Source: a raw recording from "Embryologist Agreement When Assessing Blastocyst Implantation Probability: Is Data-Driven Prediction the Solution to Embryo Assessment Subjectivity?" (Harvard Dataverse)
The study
Embryologists and a computer model graded such videos for implantation probability, and three embryologists also gave morphology scores. The deposit has no treatment or control groups. This embryo's grades and outcome are not given.

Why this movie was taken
It is one recording of many, gathered for comparing embryo assessments, not chosen to show a particular event. It shows one living human IVF embryo in a round culture microwell of a time-lapse incubator (EmbryoScope-type, inferred). Grey is label-free transmitted light at one focal plane; there is no fluorescent marker. The large ring is the wall of the well. 490 frames, about 15.0 min apart, run from 0.6 h to 122.9 h on the instrument's clock (frame 100 = 25.3 h, 200 = 50.4 h, 300 = 75.4 h, 400 = 100.4 h). Clock zero is not stated (inferred: insemination). Insemination method, culture conditions and pixel size are unknown; no stimulus is recorded. The 726 source frames were resampled to even steps; a later part with no embryo in view was cut. Made from compressed MP4, shrunk to 360 px, corner labels blanked, fixed contrast, no registration. Abrupt whole-field changes of position, focus or brightness are probably from the instrument or handling.

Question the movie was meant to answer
How does this embryo's appearance change over about five days, and when do any changes occur?

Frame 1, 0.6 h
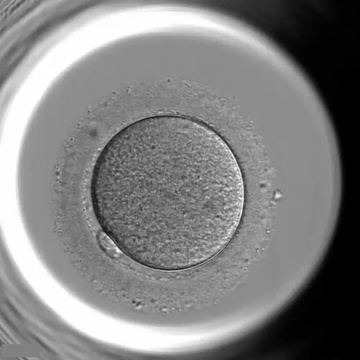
This is a single human egg, mature and probably just inseminated, inside its zona pellucida, the thick glycoprotein coat that binds sperm and later holds the dividing cells together. The egg carries nearly everything needed for the first two to three days: stored maternal mRNA and protein, mitochondria and a meiotic spindle. In human embryos generally, sperm PLCζ sets off calcium oscillations that release the egg from metaphase II. A second polar body follows within a few hours, then two pronuclei, and first cleavage at roughly a day. Major embryonic genome activation comes around the four- to eight-cell stage, then compaction and a fluid-filled blastocyst by about day five. The recording asks whether and when this embryo passes those steps.

At present the egg is one undivided cell with evenly granular cytoplasm and no visible pronuclei. One small body lies in the narrow perivitelline space, slightly flattening the egg beside it; it is most likely the first polar body, which would place the egg at metaphase II or just activated. The spindle and any sperm cannot be seen. The cumulus cells are gone, leaving only specks on the zona; stripping this early would fit sperm injection, but that is a guess, and fertilization is not yet demonstrated.

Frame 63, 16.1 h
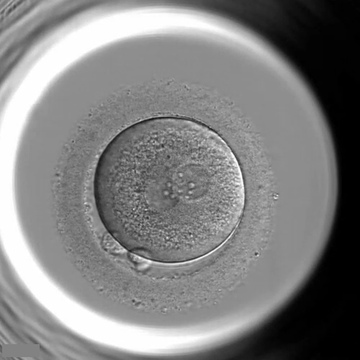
The egg has been activated and is now a zygote, with two abutting pronuclei, the pattern expected when one is maternal and one paternal. A second small body emerged beside the first between 2.1 and 2.4 h, had its own clear outline by 4.1 h, then moved apart from it. This is most likely the second polar body, marking the end of meiosis II; fragmentation of the first is possible, but the later pronuclei favour extrusion.

Nucleolar precursor bodies are visible near the egg centre by 10.9 h, and pronuclear outlines by about 12.4–13.6 h. By 16.1 h the precursors lie mostly toward the shared border. In human zygotes generally, sperm-centrosome microtubules and dynein bring pronuclei together, and chromatin gathers with nucleoli at their interface; DNA replication is probably under way.

From about 9–10 h granules withdrew from the cortex, leaving a clear rim, probably as mitochondria and other organelles moved inward along microtubules. The egg shrank by roughly 3–5% in diameter, almost all before 3 h, widening the perivitelline space around the time of polar body extrusion. Cleavage has not begun.

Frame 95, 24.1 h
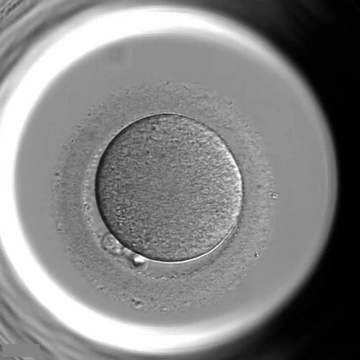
The zygote has entered its first mitosis. Until about 22 h its two pronuclei stayed side by side and enlarged slightly, with nucleolar precursors clustered near their shared border. Fewer, somewhat larger precursors are distinguishable late on, perhaps through fusion, though one focal plane makes counting unreliable. The precursors vanished between 22.1 and 22.4 h, leaving two smooth pale outlines, and by 22.6 h these were gone too. Most likely cyclin B–CDK1 activity rose, disassembling first the nucleoli and then the nuclear lamina as the chromosomes condensed.

The clear cortical rim began to fill somewhat earlier, from about 21.4 h, and by 22.6 h granules lay almost to the cell edge. The cytoplasm was therefore already remodelling before the pronuclei broke down, probably as changing microtubules and actin released organelles from the centre. The linked changes argue against the pronuclei merely drifting out of focus.

By 24.1 h the centre looks a little smoother, probably where the spindle excludes organelles, although it cannot be resolved. In human zygotes generally, parental chromosomes meet on this spindle rather than in one fused nucleus. The cell remains round, with no cleavage furrow.

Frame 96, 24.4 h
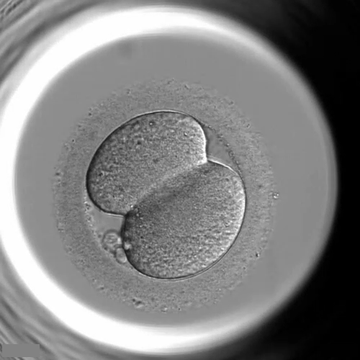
The zygote has gone through anaphase and cleaved into two cells of similar size, all between consecutive frames at 24.1 and 24.4 h. This fits one bipolar spindle separating the chromosomes into two sets and, through RhoA, assembling an actomyosin ring that pinched the cell between them. Cleavage comes about two hours after the pronuclei broke down, so most of that time went into building the spindle and aligning chromosomes, while cytokinesis was fast.

Deep notches mark both ends of the furrow, one of them near the polar bodies, and a continuous border joins them. That border is soft, probably because it tilts through the focal plane, so I cannot tell whether the membranes have sealed; a midbody bridge may still link the sisters. Both cells are elongated along the furrow and pressed together inside the zona. Granules are coarser toward their outer sides and finer near the border, probably because spindle and aster microtubules kept large organelles away from the midzone. No daughter nuclei are visible yet, and no fragments have clearly been shed.

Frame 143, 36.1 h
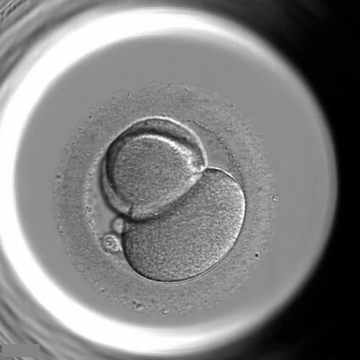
The embryo has gone through its second interphase, and one blastomere has apparently divided, giving three cells. After first cleavage the sisters flattened against each other along a sharp, straight border, so the membranes are probably sealed. Small blebs and strands at the notch opposite the polar bodies at 26.4–28.4 h had mostly receded by 34.1 h, suggesting transient cortical blebbing rather than lasting fragmentation.

Nuclei re-formed from 26.4 h, and from 28.4 h both cells held several rounded clear areas, three or more in the cell that is still undivided. They vanished together within one frame interval, by 34.6 h in the cell that has divided and by 34.9 h in its sister, about 1.5 h before cleavage. That is how nuclei entering mitosis behave and not vacuoles, so multinucleation is likely, perhaps from chromosomes enclosed in separate envelopes; lobed nuclei remain possible. Nuclear errors of this kind are common in two-cell human embryos, at 47% in one time-lapse series (PMC11805727).

Between 35.9 and 36.1 h one cell became two overlapping outlines, probably daughters stacked along the viewing axis by a steeply tilted spindle. Its sister remains undivided and without nuclear profiles, so it is probably in mitosis. The two-cell stage lasted about 11.7 h.

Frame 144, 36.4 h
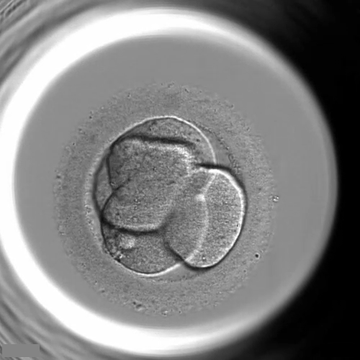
The remaining undivided blastomere has now cleaved, most likely bringing the embryo to four cells. Its loss of nuclear profiles did mark mitosis. Furrowing took no more than one frame interval, as at first cleavage, and the three-cell stage lasted less than about half an hour, so the sisters divided almost in step. The smooth oval became two overlapping daughters: one beside the polar bodies, the other at the opposite end. The spindle therefore probably lay roughly along the parent cell's long axis, with some tilt through the focal plane.

The earlier pair also reshaped. Its in-focus daughter, rounded at 36.1 h, is now angular with a notch on its outer side, probably from neighbours pushing and its own cortex contracting; an early extra furrow cannot be excluded. The daughter near the polar bodies has spread toward the zona and now overlaps them.

No daughter nuclei are visible, so whether the suspected multinucleation persisted, or chromosomes segregated evenly, remains unknown.

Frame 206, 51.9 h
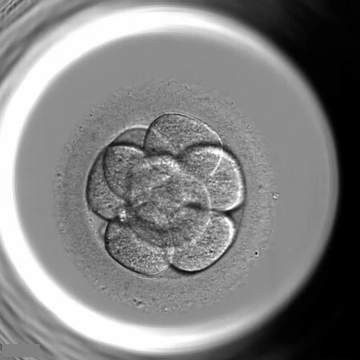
The embryo has completed another cell cycle, cleaving from about four cells to roughly eight; overlap prevents an exact count. Nuclei re-formed during the roughly ten-hour interphase: one rounded profile is visible at 44.1 h in the upper lobe of the earlier pair's in-focus cell and another in the large cell opposite. No multiple profiles are evident in either, so the suspected multinucleation may have resolved there.

The profile in the large cell faded by 45.9 h and the other by about 46.9 h, probably as these cells entered mitosis. Division then came in a burst: the large cell furrowed at 48.1 h, others had split by 48.4 h, and by 49.1 h the embryo was roughly eight cells, all within about an hour. This fits well-synchronised reductive cleavage without growth, still probably relying heavily on maternal stores as embryonic transcription rises.

The notch in the in-focus cell smoothed out around 37.1–37.4 h, then returned and deepened into a two-lobed outline that lasted until division. Its brief disappearance, and about eight cells after one round, fit a single cell moulded over its neighbours better than an early extra furrow. From 49.4 to 51.9 h the cells mainly resettled. Deep clefts remain between rounded blastomeres, so compaction has not begun.

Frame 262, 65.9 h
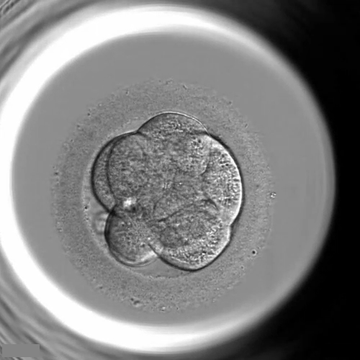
The embryo has stopped behaving as a cluster of separate blastomeres and has begun to compact, and one cell has just rounded up out of the group. From 51.9 to 58.9 h the roughly eight cells held their arrangement with no clear cleavage, as expected for a long interphase. In human embryos generally, this stage overlaps major genome activation, though transcription cannot be seen here.

Around 61.1–63.9 h the clefts became shallower and the inner cell outlines faded. By 65.6 h most cells, including the one near the polar bodies, had flattened together under a smoother shared outer border. In other human embryos, compaction depends mainly on rising actomyosin tension at the outer cell surfaces, with E-cadherin holding neighbours together; the same is probable here. Focus shift alone would not flatten the outer clefts.

Between 65.6 and 65.9 h the blastomere near the polar bodies rounded abruptly behind a deep cleft. So sudden a change, in a cell that had been compacting with the others, suggests rounding for mitosis more than chronic poor coupling. Rounded profiles seen in several cells at 63.9–65.4 h, probably nuclei, are no longer clear, which would fit neighbours approaching division too. Cell number is no longer countable, and no blastocyst cavity is visible.

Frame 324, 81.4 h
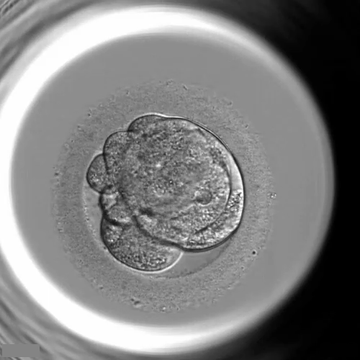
The embryo completed compaction and then partly reversed it. Between 66.6 and 68.4 h a burst of apparent divisions brought smaller, sharply bordered cells to the surface, and the rounded blastomere near the polar bodies was no longer separate, probably because it too had divided or been drawn in. Borders then faded progressively, and by 76.1 h the embryo was a smooth, tight morula with the polar bodies outside it. Cortical tension and cadherin adhesion were probably outweighing individual cell rounding.

That state was brief. A cell began to bulge on the polar-body side at 76.4–76.9 h as inner borders returned, and a larger cell stood out from about 79.1 h. By 81.4 h several rounded cells bulge there, one behind a deep cleft. Outer cells rounding for mitosis, or weakened tension and adhesion, could explain this; some may later be excluded from the embryo.

On the opposite side, a pale crescent separates the rounded inner mass from a flattened outer cell. It may be early fluid accumulation, but could be thin cytoplasm; a blastocoel is not established. A round inner profile, present from 76.9 h, could be a nucleus or a vacuole.

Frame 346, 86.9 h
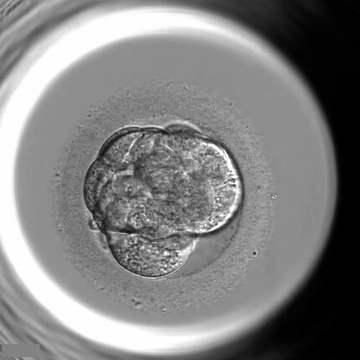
The embryo has recompacted most of its cells while leaving one largely outside. The bulging surface cells flattened one after another, those nearest the cleft by about 83.4 h and the last by about 85.1 h, into a smoother shared outline. Renewed cortical tension and cadherin adhesion after a round of mitosis could do this; the smaller cells and sharper internal borders seen from 85.1 h fit recent divisions, though changing cell overlap could also reveal such borders.

The granular cell behind the deep cleft remains bulging, with a distinct border against the main mass. Its persistence makes a brief mitotic rounding less likely and partial exclusion more likely. In one study of other human embryos, cells excluded from blastocysts had mostly lost whole chromosomes (PMC5575028), but that cannot be judged here.

The pale crescent was gone by 82.4 h as the outer cell and inner mass came together, so it was not a lasting blastocoel. The round profile was clear until 82.6 h, looked smaller by 82.9 h and was no longer distinct at 83.1 h, which could reflect nuclear breakdown, vacuole loss or movement out of focus. No stable cavity is visible.

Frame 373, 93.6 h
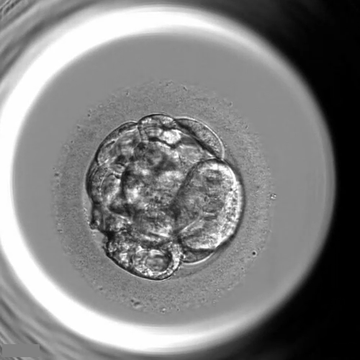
The embryo has loosened again and is remodelling into distinct outer and inner cells, possibly at the start of cavitation. Between 87.1 and 87.6 h a smooth lobe emerged in the cleft beside the excluded cell, and flattened cells spread along the zona on the opposite side, so the embryo now fills most of the space that was empty at 86.9 h. Pale patches and dark-edged gaps developed between inner cells from about 89–90 h and were strongest from 92.6 h. In human embryos generally, outer cells seal with tight junctions and Na⁺/K⁺-ATPase drives water inward into small pockets that later merge. That is plausible here, but vacuoles or simple decompaction could look similar, and no single blastocoel is established.

A large lobe has become sharply set off from the rest; its internal lines suggest more than one cell, perhaps overlapping.

The excluded cell gained a large round profile abruptly, between 90.9 and 91.1 h, perhaps a vacuole or an overlapping daughter; it then grew smaller and more granular. Between 93.4 and 93.6 h the cell turned coarse and irregular, possibly degenerating, which supports its lasting exclusion.

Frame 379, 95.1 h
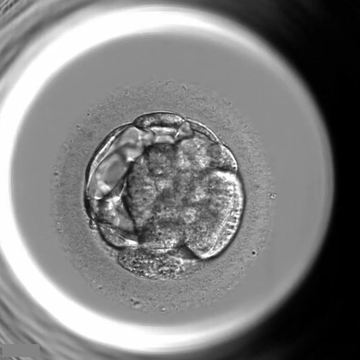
The embryo has begun cavitating, forming several fluid spaces on the side opposite the large lobe. Small gaps at 93.9 h had become clear compartments by 94.4 h, and by 95.1 h they form a wide crescent between thinly stretched outer cells and the granular inner mass. Their growth over successive frames strengthens the earlier cavitation reading over simple decompaction. Fluid is probably being pumped in across a sealing outer epithelium. The strands dividing the crescent are probably cell processes or contacts not yet pulled apart, although vacuoles could contribute, so a single blastocoel is not established.

The large lobe lost its sharp inner border by 93.9 h and now blends with the inner mass, probably through renewed adhesion, though overlap could hide a boundary.

The excluded cell lost its round profile by 93.9 h and then its crisp outline, leaving flattened, coarse granular material against the zona. This fits degeneration, probably lysis. A clear bleb beside it was prominent at 93.9–94.1 h and gone by 94.4 h, perhaps collapsing or retracting.

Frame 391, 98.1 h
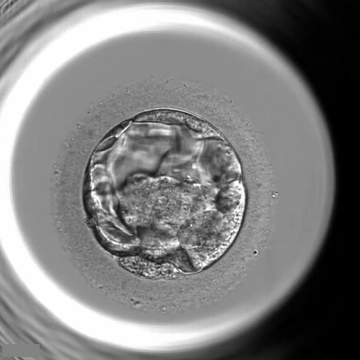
The embryo has moved from scattered fluid pockets to a dominant cavity and is now probably an early blastocyst. Until 96.6 h the crescent mainly rearranged around the granular mass. Between 97.1 and 97.6 h, fluid spaces beneath the outer cells farthest from the degenerating cell broadened sharply, and by 98.1 h they pushed the mass into roughly the other half. Fluid pumping, with pockets merging as contacts between them give way, could explain this fast step better than steady filling alone. Partitions remain, so the lumen may not be fully continuous.

The outer layer is stretching into a thin, smoother shell, probably trophectoderm, and the embryo has enlarged slightly, as expected if that epithelium now holds pressure. The granular mass probably includes the future inner cell mass, but other cells overlap it.

The large lobe is being drawn into the shared outline as its outer notch shallows. A rounded body appeared in that notch by 97.1 h and persists, perhaps a small cell or vacuole. The excluded cell's debris remains outside.

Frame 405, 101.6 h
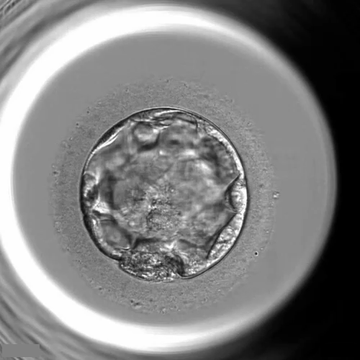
The early blastocyst has redistributed its fluid and cells, with at most a very small contraction, and a ring of outer cells now encircles a broad central area. From 98.6 to 99.9 h the one-sided cavity narrowed as the granular mass appeared to spread beneath it; by 101.1 h the middle was smoother and mostly out of focus. The diameter slipped by only about 1–2% as the cavity narrowed, most of it between 99.6 and 99.9 h, then rose by about 3–4% to 101.6 h. A little fluid may have leaked, but too little to account for the smaller cavity. More probably, the lumen extended above or below the mass, or the mass shifted along the viewing axis. A focus change could add to this, but would not explain the reshaped outer cells.

Beside the former large lobe, a granular crescent separated from the central mass from about 99.1 h and flattened against the zona. It may be stretching trophectoderm or cells left outside the epithelium. The rounded body in the notch also flattened into a cap, which fits outward pressure from continued fluid pumping. The excluded debris remains, squeezed against the zona. The inner cell mass cannot yet be identified confidently.

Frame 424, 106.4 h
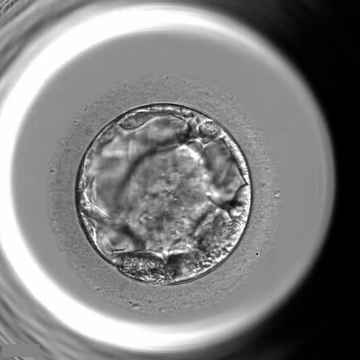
The blastocyst first eased back and is now expanding, probably because Na⁺/K⁺-ATPase-driven fluid entry has overtaken leakage across a sealed trophectoderm. Its diameter fell about 3% in small steps between 103.1 and 104.6 h, then grew about 7% by 106.4 h, pushing the zona outward; the net gain since 101.6 h is about 4–5%. Slight leakage or trophectoderm contraction could explain the dip, and the prompt regrowth shows that the epithelium could hold pressure again. The overall enlargement supports the earlier view that the narrowed cavity was mainly a redistribution of fluid.

By 106.4 h the clear space opposite the notch has widened and its partitions have become less evident, consistent with pockets merging. A continuous curved edge now separates it from a broad granular mass. This mass probably includes inner cell mass, but overlying trophectoderm could contribute.

The granular crescent lost its straight inner border around 104.1 h and rounded into an inward-bulging lobe by 105.6–106.4 h. It therefore did not simply keep stretching; contraction, mitotic rounding or displacement by neighbours could explain this. Near the outer wall opposite the debris, two rounded profiles at 104.9 h gave way to a flattened cell and a small granular body, perhaps following division. The excluded debris remains compressed outside.

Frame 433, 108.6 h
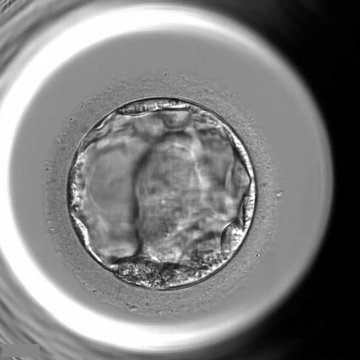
The blastocyst is expanding faster and joining its fluid spaces into a larger lumen. Its diameter grew about 7% in 2.2 h, roughly one-fifth more volume if near-spherical, with no collapse, so trophectoderm junctions are probably holding pressure as ion-driven water entry continues. The zona's inner face moved outward more than specks on its outer side, showing that the coat is being stretched thinner.

A lower compartment lost its oblique partition between 107.6 and 107.9 h, leaving one clear space along the granular mass. Strands on the opposite side also disappeared, probably as cell contacts yielded to pressure, though some may have left focus. The small body near the former notch flattened into the outer layer by 107.6 h, while the inward-bulging granular lobe shrank toward the wall, retaining a compact rounded cap.

The mass is now narrower and sharply bounded on its lumen side. It probably contains inner cell mass, but overlying trophectoderm still prevents confident identification. The excluded debris remains compressed against the zona.

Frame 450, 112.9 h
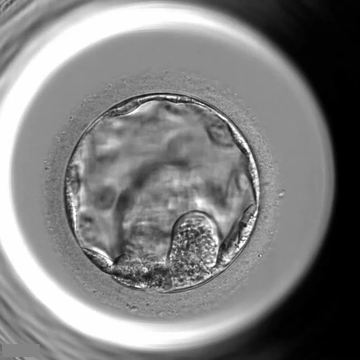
The embryo is now a full blastocyst: its inner mass looks shorter against one wall while the lumen opens around it, and the shell has begun to contract and refill. Diameter fell about 3.5% within one frame interval, between 110.6 and 110.9 h, roughly a tenth of the volume if near-spherical, and was regained by about 112.1 h. Brief leakage or trophectoderm actomyosin contraction could explain the step, and the regrowth means the epithelium resealed or stayed sealed. Net growth over 4.3 h was therefore only 3–5%.

The mass's free edge receded toward the debris-side wall, most clearly after 112.1 h, leaving it shorter and broader. This makes inner cell mass more likely, through cell adhesion and pressure from surrounding fluid, though movement along the viewing axis could contribute. Outer cells are mostly thin with spaced thicker bulges, as expected of stretched trophectoderm, and the compact cap has flattened along the wall.

A coarse granular body beside the debris has done the opposite, doming inward from about 108.9 h and becoming a tall, smooth-edged lobe by 112.9 h. Lumen pressure alone would flatten it, so it is probably a contracting or swelling cell, or excluded material pushing trophectoderm inward. It may be the earlier granular lobe re-emerging, but I cannot trace it or tell whether it is viable.

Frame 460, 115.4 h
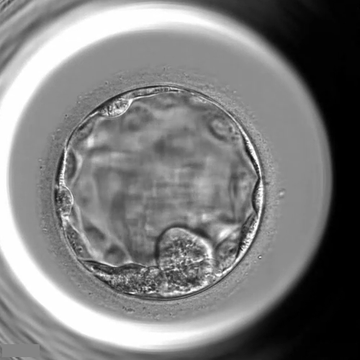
The blastocyst contracted in two steps, then resumed rapid expansion. Its diameter fell about 3% between 113.1 and 113.4 h, recovered by 113.9 h, and fell about 4% more by 114.1 h while outer cells thickened; it then rose about 12% by 115.4 h. Leakage or trophectoderm actomyosin contraction could explain such sudden dips. The quick rebounds, within half an hour to an hour, mean the epithelium was still sealed or resealed, with ion-driven water entry again exceeding loss. The zona is thinner, and most trophectoderm cells are drawn into thin sheets between spaced cell bodies. Two compact granular bulges could be cells rounding for mitosis.

The granular lobe shortened and broadened from 114.1 h, leaving a clear cap as its granules settled toward the wall, as rising pressure might cause. A thin membrane now covers the granular material beside it, supporting excluded cells or debris trapped between trophectoderm and zona.

The inner mass lost its curved edge after 114.1 h, through flattening or leaving focus. That weakens my earlier reading that it was drawing against the debris-side wall; it may lie mainly above or below this plane.

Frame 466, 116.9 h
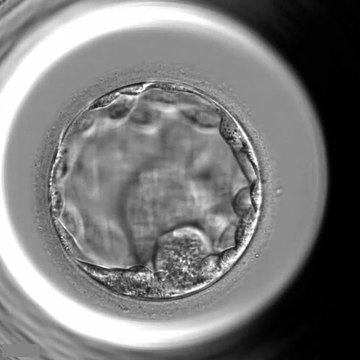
The blastocyst went through another brief contraction and recovered, so its trophectoderm is cycling between pressure build-up and release. Its diameter fell about 6% between 115.6 and 115.9 h, roughly 15–20% of the volume if near-spherical. It then regrew over about an hour, ending slightly larger than before. The abrupt fall suggests brief leakage through junctions, actomyosin contraction or both; the slower recovery fits resealing and ion-driven water entry. Outer cells thickened as the shell shrank and partly thinned again as it stretched.

The granular lobe rounded up during the contraction, then shortened and regained its clear cap by 116.9 h, supporting a soft body shaped by lumen pressure. The two compact bulges flattened; mitosis remains possible, but no paired daughters were clear. A rounded profile now bulges from the wall opposite one of them.

A broad curved edge beside the lobe, faint from 115.9 h, is clear by 116.9 h. This favours an out-of-focus inner mass over one that had flattened away, though its depth remains uncertain.

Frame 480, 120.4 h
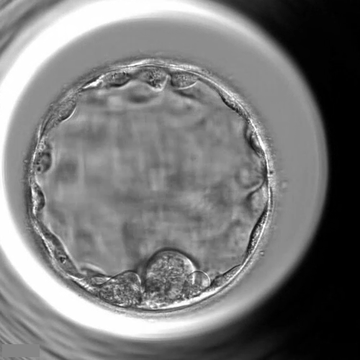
The blastocyst is expanding strongly, with its trophectoderm apparently holding pressure as ion-driven water entry exceeds leakage. Diameter rose about 11–12% by 119.1 h, roughly 35–40% more volume if near-spherical, then nearly levelled off without a visible collapse. The zona has thinned markedly and its outer surface now lies close to the trophectoderm, but no breach or hatching is visible. The slowdown could reflect resistance from the stretched coat and epithelium, or greater leakage. The outer cells form thin sheets between spaced cell bodies, and the rounded wall profile flattened by 118.1 h.

The granular lobe now looks like part of a cluster: a small clear-edged body rounded up beside it from 117.4 h, more outlines appeared at its base by 118.1 h, and neighbouring granular material had domed by 120.4 h. These are probably loosely attached cells or fragments, excluded or degenerating. The lobe was domed again at near-maximal expansion, so lumen pressure alone does not set its shape.

The broad curved edge faded, leaving the inner cell mass unconfirmed; it may have flattened or left focus.

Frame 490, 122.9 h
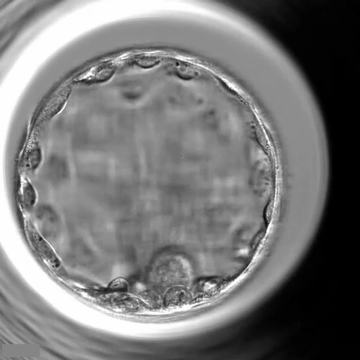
The blastocyst has resumed expansion, so the slowdown before 120.4 h was a pause, not the limit set by its stretched coat. Its diameter rose about 7–8% over 2.5 h, at a fairly even rate after 120.6 h and still continuing in the last frames, without a visible collapse. That is roughly a quarter more volume if near-spherical, and implies a trophectoderm still sealed well enough for ion-driven water entry to exceed leakage. The thick outer cells opposite the cluster flattened early, leaving lens-shaped cell bodies, probably around nuclei, between thin sheets. The zona is thinner still, but no breach or hatching is visible.

The large lobe remained domed but lost its sharp edge between 122.4 and 122.9 h, while smaller rounded bodies became clear at its base. Nearby trophectoderm stayed sharp, so the lobe probably moved along the viewing axis. These bodies may be loose cells or fragments; their viability is unknown.

The recording ends with an expanded, unhatched blastocyst that is still enlarging. Its inner cell mass remains unconfirmed; the lobe could even include part of it.

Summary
A fertilized human egg divides its stored cytoplasm without growing, joins its cells into one tissue, then uses an ion-pumping epithelium to inflate a cavity. This egg probably extruded its second polar body between 2.1 and 2.4 h, showed two pronuclei by 13.6 h and lost them between 22.1 and 22.6 h. It cleaved into two cells at 24.4 h, about four by 36.4 h and roughly eight by 49.1 h. Compaction began around 61–65 h, probably through cortical tension and cadherin adhesion, was interrupted by apparent divisions at 66.6–68.4 h, and produced a smooth morula by 76.1 h. The embryo loosened almost at once, recompacted by 85.1 h and left one cell largely outside. Fluid pockets were clear by 94.4 h, and a dominant cavity formed around 97–98 h. The trophectoderm then stretched into thin sheets, with sudden contractions of 3–6% in diameter at 110.9, 113.4, 114.1 and 115.9 h. By 122.9 h the blastocyst was about 1.7 times the egg's diameter inside a much thinner zona, unhatched and still enlarging.

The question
The movie answers clearly for the main outward stages and partly for the details. Appearance changed through pronuclear formation and loss (about 12.4–22.6 h), three rounds of cleavage (24.1–24.4, 35.9–36.4 and 48.1–49.1 h), reversible compaction (61–86 h), cavitation (93.9–98.1 h) and expansion (mainly from 104.6 h). Early events are timed to within a frame or two, but compaction and cavitation are gradual, so their start times are judgments. Exact cell number after four cells and internal cell fates remain unresolved in one focal plane. The 122.9 h frame shows expansion, but no confidently identified inner cell mass. Implantation potential cannot be judged here.

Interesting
1. Both two-cell blastomeres held several nuclear profiles from 28.4 h, and in each cell these vanished together at 34.4–34.9 h, about 1.5 h before cleavage, as nuclei do. Single profiles appeared in two later cells at 44.1 h. Separately enclosed chromosomes may have regrouped at mitosis. Confidence is fairly good for the multiple profiles and low for the regrouping, since two of four cells were hidden. Nuclear errors affected 47% of two-cell embryos in one series (PMC11805727). Multi-plane imaging with a chromatin and lamin label in donated embryos would test it.

2. One cell stayed outside after recompaction and looked degenerate by 93.6–95.1 h, and its debris remained while the rest formed a blastocyst. This could remove an abnormal cell; in other embryos, excluded cells had mostly lost chromosomes (PMC5575028). Exclusion is fairly certain, the reason here unknown. Lineage tracing and sequencing excluded cells against trophectoderm and inner cell mass would test it.

3. Between 110.6 and 115.9 h the blastocyst lost 3–6% of its diameter four times, each within one frame interval, and regrew in about half an hour to an hour and a quarter. None followed in the later, faster expansion. The changes are clear, but leakage and actomyosin contraction are both possible. Faster imaging with a lumen tracer and a myosin reporter could separate them.

